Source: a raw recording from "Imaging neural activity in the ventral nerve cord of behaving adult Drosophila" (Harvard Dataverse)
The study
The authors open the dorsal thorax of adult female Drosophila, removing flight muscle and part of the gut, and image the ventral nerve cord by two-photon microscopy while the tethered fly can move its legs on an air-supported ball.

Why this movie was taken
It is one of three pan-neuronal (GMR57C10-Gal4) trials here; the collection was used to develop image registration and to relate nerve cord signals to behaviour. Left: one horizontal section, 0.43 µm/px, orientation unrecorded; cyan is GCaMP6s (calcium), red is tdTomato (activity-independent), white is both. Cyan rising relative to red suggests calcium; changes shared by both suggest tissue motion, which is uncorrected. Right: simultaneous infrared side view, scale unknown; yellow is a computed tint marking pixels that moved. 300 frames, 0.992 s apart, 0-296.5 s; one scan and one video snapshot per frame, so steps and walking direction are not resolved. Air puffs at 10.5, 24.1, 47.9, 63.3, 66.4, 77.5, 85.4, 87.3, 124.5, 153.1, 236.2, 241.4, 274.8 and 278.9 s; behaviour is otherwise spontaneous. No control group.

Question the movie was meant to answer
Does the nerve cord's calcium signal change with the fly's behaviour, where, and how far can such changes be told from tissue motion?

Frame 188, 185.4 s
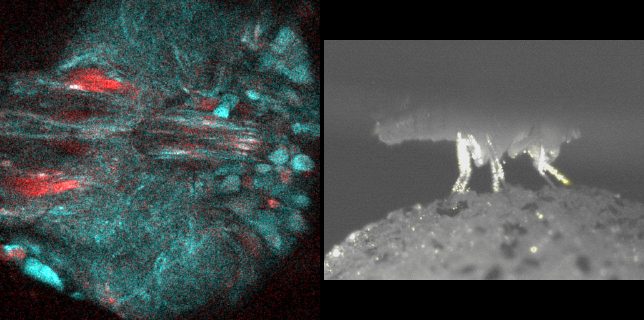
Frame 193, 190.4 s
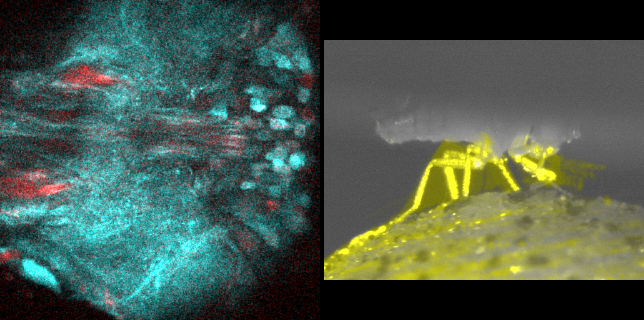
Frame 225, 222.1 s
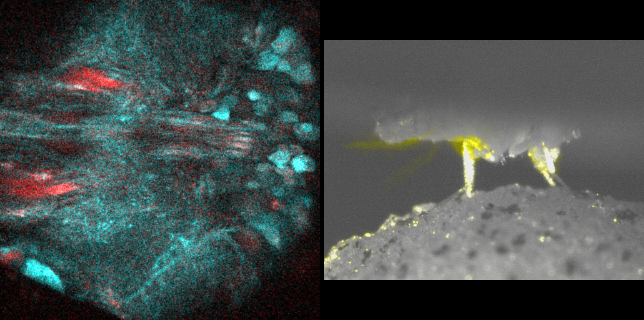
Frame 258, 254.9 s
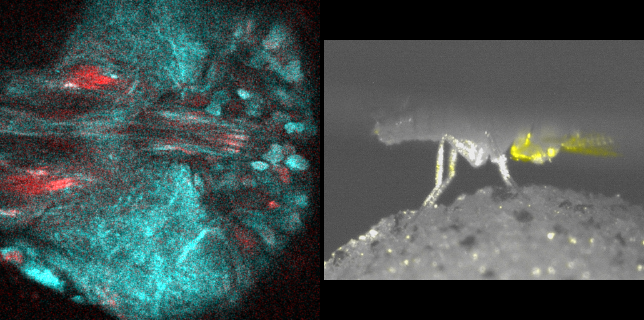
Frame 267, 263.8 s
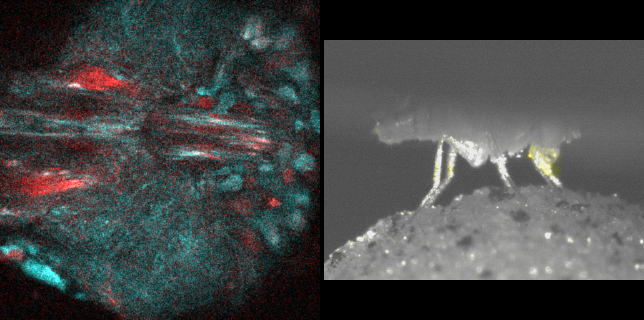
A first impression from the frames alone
The active neuropil moves along the cord with the legs in use. Seen: in foreleg action (27.8, 134.9, 201.3, 254.9 s) GCaMP6s is strongest toward the soma-rich end. In whole-body movement (93.2, 105.1, 126.9 s) both ends and the midline are bright. When the hind legs dominate (218 to 221 s) the soma-ward excess is gone and a band beside the bundles stays brightest. At 254.9 s the split is strong although the bundles lie within about 1 µm of their 249.9 s position. Known: each leg pair has its own thoracic neuromere. Inference: one plane may span the foreleg neuropil and the border with the next segment, so the ratio of the two regions could report which legs work. Plane shift during foreleg posture is only partly excluded.

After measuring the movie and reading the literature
Foreleg grooming and walking light different nerve-cord zones
In one fly, all 7 front-leg grooming bouts made the front part of the imaged nerve-cord plane relatively brighter than walking did, the single hind-leg grooming bout shifted nothing, and the source paper already maps grooming against walking.

The reader saw the bright part of the nerve cord move with the legs in use. Half of that holds, in one fly.

What is missing comes first. Depth was not measured, middle legs never move alone, no segment boundary is labelled, and neither of two other flies gives a clear repeat. One leans the same way in a few scans contaminated by decay; the other has only four candidate scans.

When the fly rubs its front legs in the air, calcium is strongest in the soma-ward half of both lobes; when the whole body moves, the bundle-side and midline neuropil is also bright. In the lower lobe all 7 foreleg bouts have a higher front/back ratio than all 22 walking bouts. In the upper lobe all 7 exceed the 15 walking bouts not preceded by foreleg action, but 2 of 22 that follow grooming overlap. The difference map repeats between alternate bouts (r 0.89) and is roughly mirrored (r 0.78). It is not a sliding patch: one soma-ward core is brighter in walking.

Tissue motion contributes. The cord shifts about 2 µm in the foreleg posture, and the reader's control at 250 and 255 s compares two scans in that same posture. Pairing scans by tdTomato position and appearance leaves 23 of 24 differences positive per lobe, though matches are imperfect and walking partners reused. The red ratio also follows green; similar slopes in all neuropil regions suggest bleed-through.

Processing is unlikely to make the split. Display gamma and contrast are the same for every scan, saturation is about 0.2%, the effect appears in single unaveraged scans, and its sign holds in 9 of 9 shifted lower-lobe regions. A single plane scanned at 1 Hz does allow depth change and calcium carry-over, which remain partial explanations.

The hind-leg half fails. The cited 218-221 s is walking with forelegs still moving. In the only clear hind-leg grooming bout (frames 225-229) neither zone rises; both fall, more slowly than in quiet periods, so weak unselective drive is possible.

Best reading: mainly foreleg neuromere, with different zones for grooming and walking. The zones are seen; the segment is inferred partly from a sister trial, and cause is untested. A mesothoracic bundle-side zone is not excluded.

The nearest paper is the source, whose Fig. 2 maps grooming and walking pixel by pixel in such sections. I could not view the figure. What is added is the position-matched check, the bout counts and one negative hind-grooming bout.

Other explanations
1. Adjacent segment: the bundle-side zone is mesothoracic or the T1/T2 border. For: it is active in whole-body movement, when middle legs move. Against: hind-biased scans match ordinary walking; the one hind-grooming bout shifts nothing, which bears on T3 but not T2. Middle legs never move alone here. About 20% for the bundle-side zone; the leg-pair code as stated is not supported.

2. Plane shift or deformation in the foreleg posture. For: dx follows the ratio (rho 0.60); foreleg bouts are displaced 1.5 to 11.3 px against -2.7 to 3.2 in walking; walking scans with dx > 3 px have higher ratios than those below 2 (lower +0.01 against -0.17), some after grooming. Against: 23 of 24 matched pairs stay positive, and bouts at dx 1.5-3.7 and 5-11 px have similar ratios. Probably part of the effect; about 15% as main cause.

3. Calcium carry-over at 1 Hz. It explains the overlap at frames 206-209 and slow falls, but excluding walking bouts after foreleg action sharpens the separation. About 5%.

4. Descending drive, sensory return or ascending fibres rather than local premotor activity: not separable with a pan-neuronal driver.

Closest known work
PMC6197219 (source, passages opened; nearest): same driver, preparation, plane type and grooming-versus-walking regression. It differs in nonrigid registration. What is left as new is small: a position-matched check, bout counts, and one negative hind-grooming bout.

PMC9605690 (passages opened): descending axons for walking (dorsal) and head grooming (ventral) are largely spatially segregated in the neck connective. Axons in the neck, not leg neuropil.

PMC2737123 (passages opened): leg motor neuron dendrites form a myotopic map in prothoracic neuropil, with anterior and posterior branch differences. Anatomy, not activity.

PMC12844901 (passages opened): 13A/13B inhibitory premotor neurons shape front-leg grooming; a possible substrate, no matching population map in the passages read.

PMC8665017 (passages opened): proprioceptor subtypes project to distinct VNC regions; a possible sensory contribution.

PMC9411199 (passages opened): long-term VNC imaging with access to T2 and T3; no leg-pair map seen.

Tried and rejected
A library registration call failed and was replaced by custom cross-correlation. GCaMP/tdTomato division was avoided because red appears to carry green. Kernel-smoothed position covariates overfit (cross-validated R2 down to -6), so weight rests on matched scans and bout counts. Pairing foreleg with resting scans matched poorly (median distance 2.25), so it was not relied on. Plain foreleg-minus-walking maps in the other two flies mostly show overall amplitude. Frames 45-50 were dropped as a decay control because activity rose again. Not possible with these data: measured depth, isolated middle-leg movement, labelled boundaries.

